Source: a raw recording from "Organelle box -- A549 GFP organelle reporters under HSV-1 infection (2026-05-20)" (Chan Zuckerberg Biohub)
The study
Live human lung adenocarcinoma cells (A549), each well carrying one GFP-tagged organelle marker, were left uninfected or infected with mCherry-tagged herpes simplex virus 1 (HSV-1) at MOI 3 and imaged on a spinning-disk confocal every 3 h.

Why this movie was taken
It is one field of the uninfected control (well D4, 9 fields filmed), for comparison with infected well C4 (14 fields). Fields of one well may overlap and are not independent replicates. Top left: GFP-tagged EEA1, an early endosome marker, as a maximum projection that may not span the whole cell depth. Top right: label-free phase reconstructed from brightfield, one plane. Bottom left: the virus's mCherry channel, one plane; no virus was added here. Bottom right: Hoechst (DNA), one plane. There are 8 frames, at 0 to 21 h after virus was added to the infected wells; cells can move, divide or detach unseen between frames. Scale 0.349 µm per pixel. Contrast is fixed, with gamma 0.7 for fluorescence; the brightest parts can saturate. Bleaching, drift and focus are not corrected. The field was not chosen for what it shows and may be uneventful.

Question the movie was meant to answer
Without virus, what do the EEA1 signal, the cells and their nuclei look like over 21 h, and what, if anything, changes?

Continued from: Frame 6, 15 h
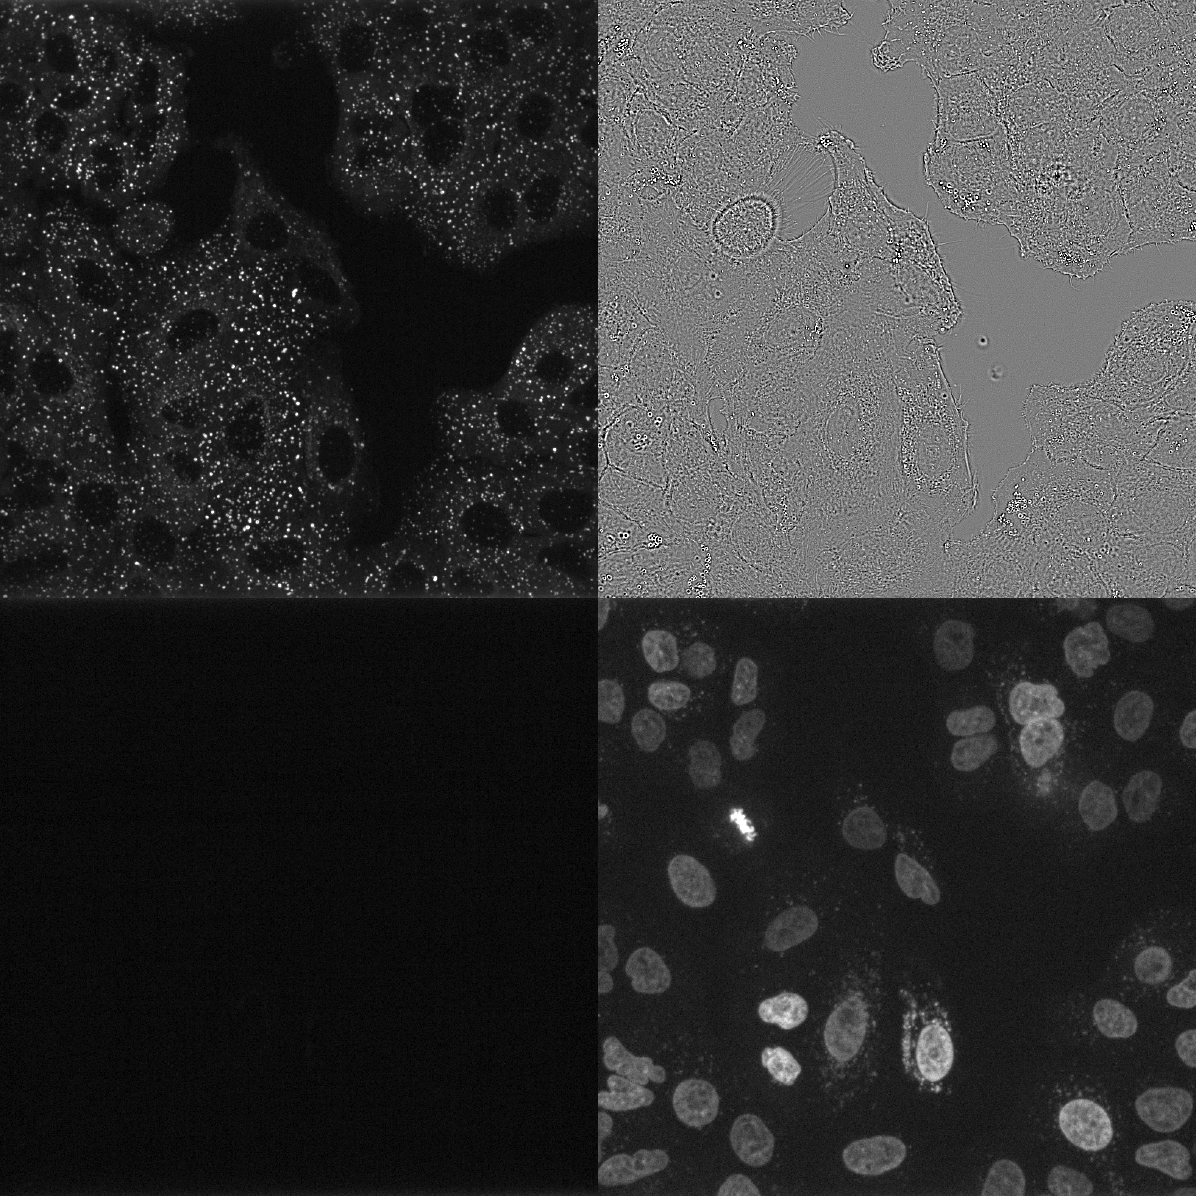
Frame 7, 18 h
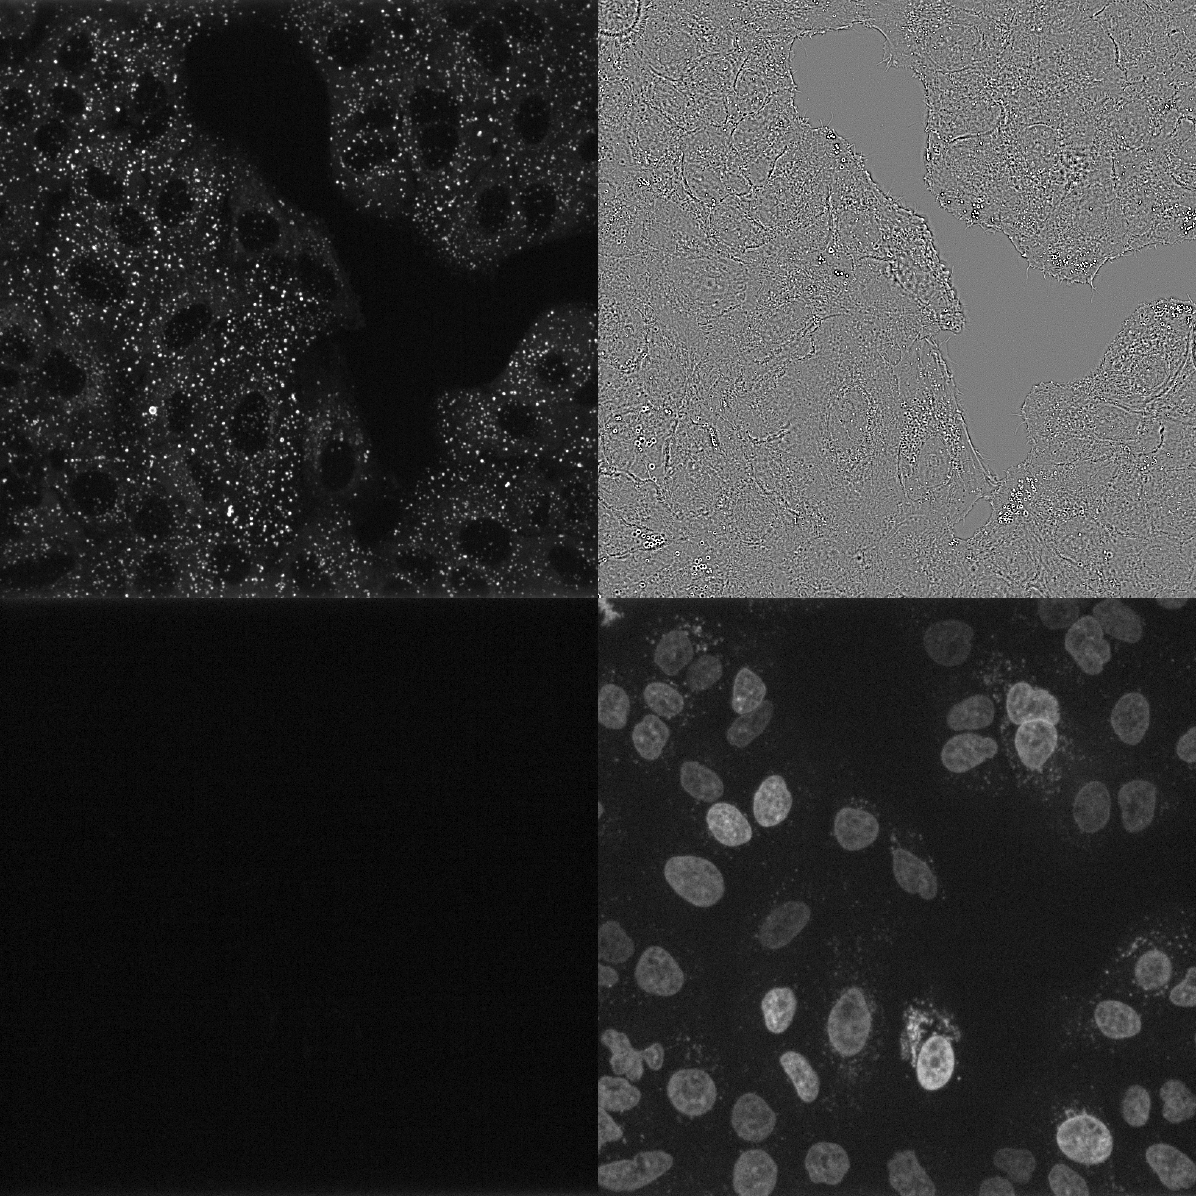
The metaphase cell has completed division: two smooth, speckled nuclei now lie side by side where its plate stood. Flattened cytoplasm covers the substrate crossed by retraction fibres, and EEA1 puncta surround both nuclei without the mitotic haze, fitting re-spreading and thinning. The earlier lumpy daughters have smoother, dimmer nuclei as chromatin decondenses. By contrast, nuclei at the left-hand island's outer margin remain lobed, one with a knob on a narrow neck, so faulty segregation is possible there, though overlapping nuclei could look similar. Another rounded cell with condensed DNA appears at the field's upper corner.

Cell fronts have now met across the top of the gap. At its lower end, where the islands were already in contact, a cell bridge has cut off a small hole, so contact is spreading up from there.

EEA1 puncta remain dispersed, but one beside a recent daughter nucleus is a bright ring almost 3 µm across, probably an enlarged endosome carrying EEA1 on its limiting membrane. In the central-edge cell with one bright, undivided nucleus, Hoechst specks still form a cap beside that nucleus, as they have since 0 h, perhaps in clustered lysosomes. The mCherry channel stays empty.

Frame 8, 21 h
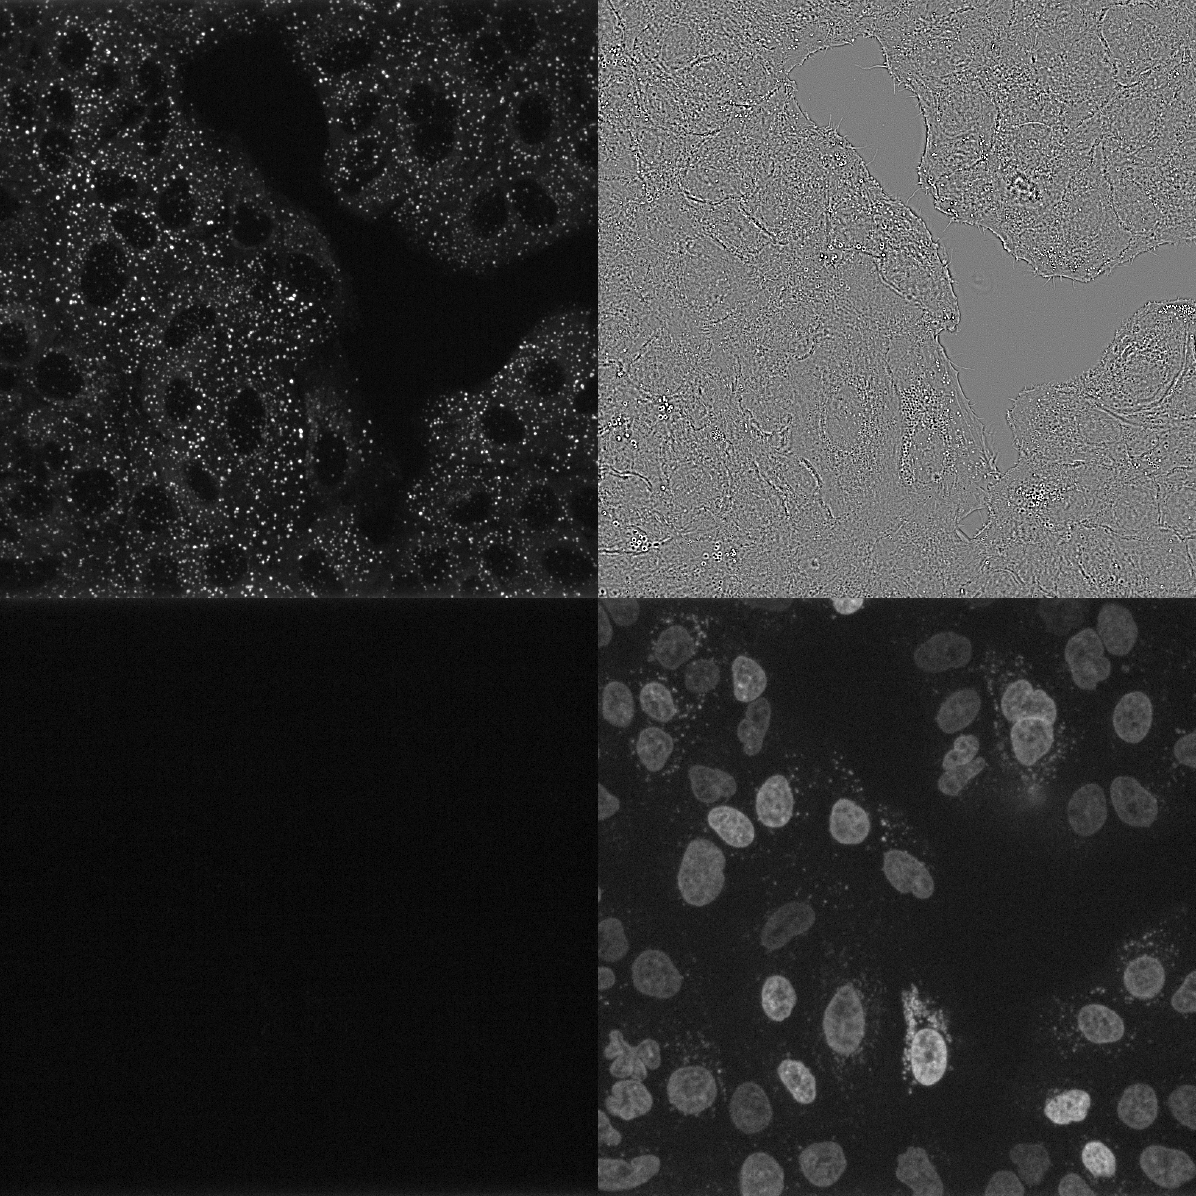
The uninfected culture is still dividing at 21 h. In the lower-right cells, one large, Hoechst-bright nucleus has been replaced by two smaller, lumpy ones, probably daughters whose chromatin is still decondensing. Two dim nuclei now occupy the upper corner where a rounded cell held condensed DNA, so that cell probably divided too.

The left-margin nucleus remains strongly lobed long after its neighbours smoothed out. Because its predecessor was lobed before the 12 h mitosis, an inherited nuclear or chromosomal abnormality is as likely as one faulty division. In the upper-right island, the nucleus that has become folded or split probably belongs to the daughter that left mitosis with a tail at 3 h and often kept a knob since. A compact refractile remnant with out-of-focus Hoechst haze there is probably dead-cell debris above the layer.

The gap keeps closing, losing a further 10 to 20% of its area, with a fine process reaching across its narrow waist. EEA1 puncta remain dispersed; the ring and brightest clump are gone, so neither marks lasting enlargement. Hoechst specks in cytoplasm are about twice as dense as at 0 h, possibly dye accumulating in lysosomes. With mCherry still empty, division, occasional death, misshapen nuclei and dispersed puncta form this field's virus-free baseline.

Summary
A549 cells recruit EEA1 to early endosomes through Rab5 and PI3P, where it tethers incoming vesicles for fusion. In this uninfected field that compartment stayed as scattered puncta from 0 to 21 h, while the cells divided, migrated and occasionally died. A metaphase cell at 0 h had given way to two nuclei by 3 h. By 6 h new daughter pairs lay at the central edge and in two parts of the left-hand island, and an upper-right cell held a probable prometaphase ring, replaced by interphase nuclei at 9 h; a right-hand nucleus had also become two by then. Several left-hand cells were in mitosis at 12 h; most had interphase nuclei by 15 h, when another cell reached metaphase and a bright oval nucleus had become two. That metaphase cell had divided by 18 h, and a further bright nucleus by 21 h. One upper-right cell was dying at 9 h and left debris. Spreading fronts filled the hole in the left-hand island and joined the main islands first at the gap's lower end (9 h), then across its top (18 h), leaving an open middle.

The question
Largely, yes, for this field. EEA1 puncta remained dispersed in every frame: about 60 per 1000 µm² of cell at 0 h and 66 at 21 h, with unchanged typical size. The brightest puncta and the haze dimmed by about 15%, which bleaching, focus or spreading could explain; isolated rings at 15 and 18 h did not last. Two sibling control fields were similarly steady, whereas in one infected field puncta density roughly halved as mCherry rose and cells shrank or rounded. Clear changes here were in the cells: nuclei in focus rose from about 35–40 to 55 through division and some inward movement, and open substrate fell from about 28% to 9% of the field. Most nuclei stayed smooth, but some were persistently lobed. Cytoplasmic Hoechst specks about doubled in density. The mCherry channel stayed at background. Fields of one well are not independent, and none can separate normal behaviour from imaging stress.

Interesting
1. Misshapen nuclei can outlast a division. The tailed daughter of the first metaphase cell kept a knob at 6, 9 and 12 h, looked smooth at 15 h, and was knobbed again at 18 h and apparently folded or split at 21 h. The left-margin nuclei were lobed both before the 12 h mitosis and from 15 to 21 h. Missegregation, a weak envelope or overlapping nuclei could explain this. I am moderately sure of the shapes and lineages, not the cause. Faster imaging with lamin and centromere markers, with and without Hoechst and light, would test it.

2. Rounded mitotic cells kept EEA1 puncta at ordinary densities at 0, 12 and 15 h. Their haze was similar at all three times and somewhat above interphase cytoplasm, as a thicker cell would project; the 6 h ring cell had fewer, fainter puncta and no extra haze. Partial release of EEA1 is therefore possible but not shown. My confidence is low. Full-depth stacks and a cytosolic volume marker would separate these.

3. The central-edge cell carried a cap of Hoechst-positive specks beside one bright, undivided nucleus throughout, while other bright nuclei divided, and specks increased across the field. Dye may collect in lysosomes, perhaps most in an arrested cell. The pattern is clear; the meaning is a guess. LysoTracker, a FUCCI cell-cycle reporter and an unstained control would help.

